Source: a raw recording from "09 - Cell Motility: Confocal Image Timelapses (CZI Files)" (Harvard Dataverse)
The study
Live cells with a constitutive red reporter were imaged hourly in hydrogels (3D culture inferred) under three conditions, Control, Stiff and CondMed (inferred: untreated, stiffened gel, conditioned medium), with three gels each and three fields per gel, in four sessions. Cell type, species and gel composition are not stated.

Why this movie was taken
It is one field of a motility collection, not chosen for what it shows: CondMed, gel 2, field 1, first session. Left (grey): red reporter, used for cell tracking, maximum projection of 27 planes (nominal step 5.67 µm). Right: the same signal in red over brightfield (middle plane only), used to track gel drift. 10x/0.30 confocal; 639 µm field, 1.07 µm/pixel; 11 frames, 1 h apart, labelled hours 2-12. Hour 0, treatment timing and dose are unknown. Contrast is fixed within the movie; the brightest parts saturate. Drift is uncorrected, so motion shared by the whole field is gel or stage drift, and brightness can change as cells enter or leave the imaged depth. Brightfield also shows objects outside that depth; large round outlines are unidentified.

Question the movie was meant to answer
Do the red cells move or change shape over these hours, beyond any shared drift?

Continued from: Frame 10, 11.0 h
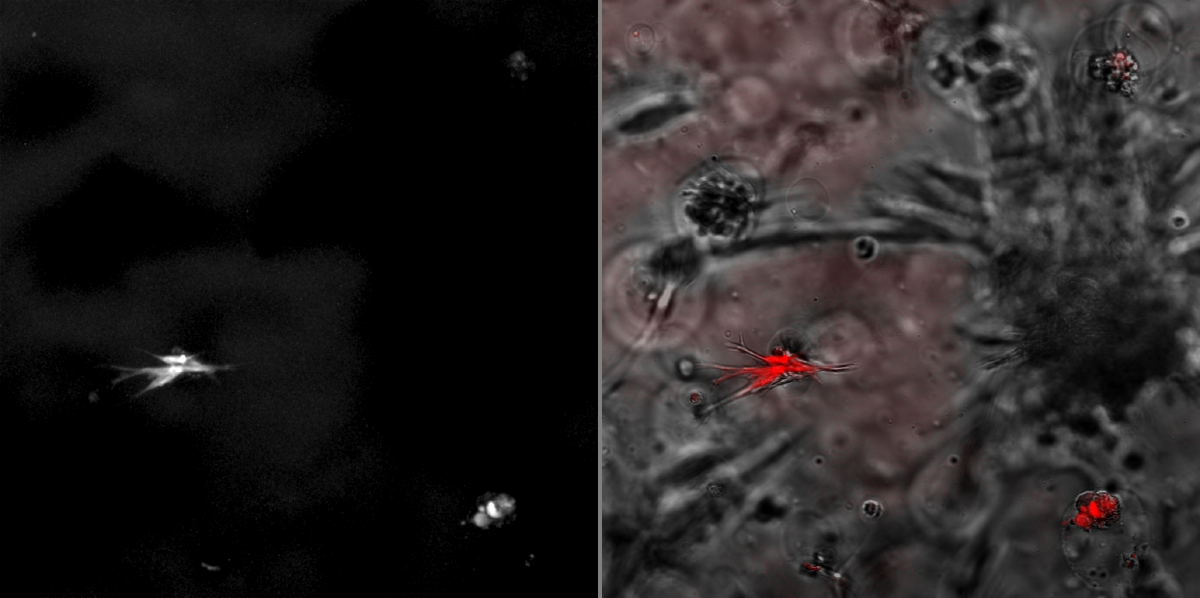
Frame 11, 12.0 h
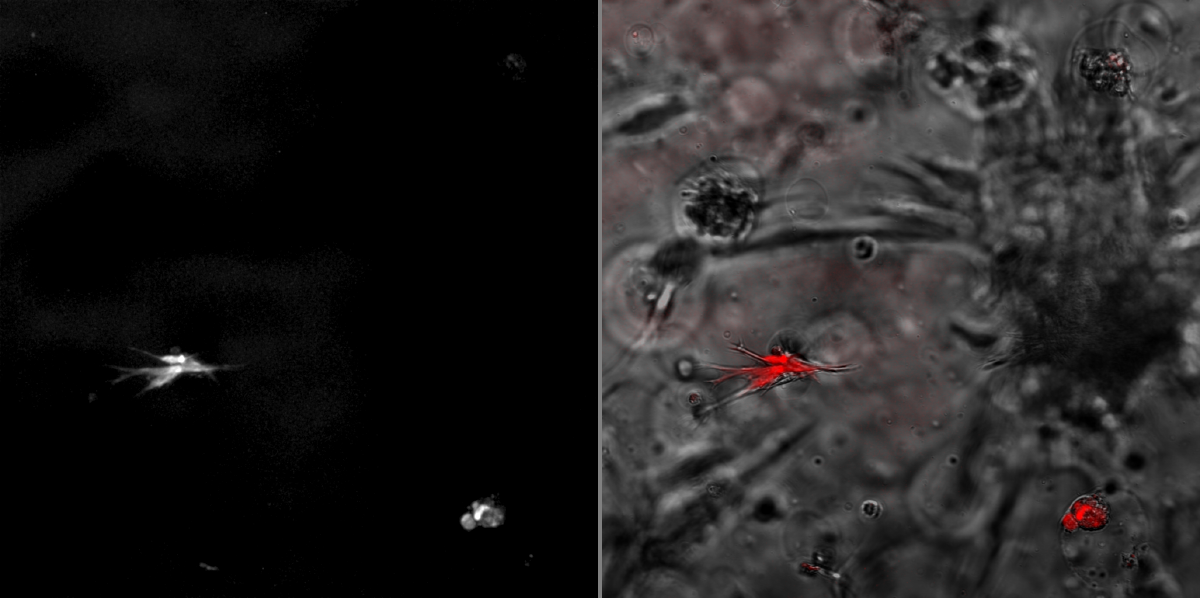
The dark central-right mass changes its attached strands unevenly. The upper spike on its left has become darker, thicker and bent, while the bundle below is visible over a shorter stretch, yet its tip stays put. Slackening tension could bend a still-attached process, although movement in depth is an alternative. The mass again recedes at lower right, by roughly 15 µm.

The lower-right bodies shift about 12 µm beyond the drift toward the rim of their round outline, with the smooth body leading, and press into a rounder mass, while neighbouring spheres hardly move. Sliding or rotation within the outline fits this better than crawling, since no protrusion appears, and the bodies keep their reporter. The upper-right cluster also slides about 8 µm toward the rim of its own outline, with fine filaments at its corners. Its reporter is dimmer still, consistent with continued degeneration, though the background haze dims too.

The left-hand cell regains a little reporter in its uppermost process, far less than it held at 4 h, suggesting slight cytoplasmic flow within a stable protrusion. Its second process still reaches about 25 µm further than at 2 h in brightfield. Across ten hours it adjusts its processes without migrating.

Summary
Cells in a gel hold position when their adhesions balance actomyosin tension, and change shape when that balance or the cell itself fails. The well-spread left-hand reporter cell stays anchored from 2 to 12 h; its body follows the field's drift of 10-11 µm to within about 3 µm, while reporter first enters a side branch of its uppermost process and then largely withdraws (4-7 h), and a second process reaches about 25 µm further in brightfield, mostly after 8 h. The upper-right and lower-right cells sit inside round outlines about 100 µm across. The upper-right cell moves to the rim by 3 h, drops back in lobes by 4 h, and loses most of its reporter, fastest between 4 and 5 h. It nevertheless holds a thin process to the rim from 5 to 9 h, so degeneration is likely but not proven. The lower-right bodies flatten, round and lobe repeatedly without gripping the gel, yet keep their reporter, so membrane failure is less likely there. Among unlabelled structures, one strand gives way between 7 and 8 h and does not re-extend, and the central-right mass recedes at its lower right from about 6 h.

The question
Partly answered. The reporter-bearing structures change shape, but none clearly migrates through the gel. The left-hand cell makes no net move beyond a few micrometres, although it slowly extends one process. The upper-right cluster ends roughly 25 µm from its start beyond drift, about 15 µm of it between 2 and 3 h, but moves back and forth inside its outline. The lower-right group shifts about 12 µm, mostly at 11-12 h, also inside its outline. Early movement of the upper-right cell toward an attached process could be traction; the rest looks passive. A control field from the same collection also shows a spread reporter cell that stays within 2-3 µm of drift, and the same round outlines, so neither is special to conditioned medium. With one clearly spread cell here and hourly frames, an effect of the medium cannot be judged.

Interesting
1. The lower-right smooth body stays beside its larger neighbour until 10 h, then swings about 15 µm to its lower-left flank in one hour and moves on to the rim by 12 h. This suggests free rotation or sliding within a cavity. A granular sphere wrapped by a bright reporter crescent also occurs in a spread control cell, so that appearance alone does not mean fragmentation. Confidence is high for the swing and moderate for the cavity. Labelled gel, a death dye and imaging every few minutes would test it.

2. The unlabelled strand loses at least the 45 µm visible within the field in an hour, and its dark end then draws in by about 8 µm more. This could be tail recoil after adhesion failure. I am fairly sure the strand changed, less sure why. A membrane label and z-stacks, with and without a myosin inhibitor, would separate recoil from movement in depth.

3. The dark mass recedes by about 120 µm along its lower-right edge between 6 and 12 h while the former site of the granular sphere darkens, but its dark area does not shrink. That fits a shifting or tilting aggregate, or a depth change, better than simple contraction. Confidence is low. Nuclear labelling and embedded beads would reveal cell number and traction.

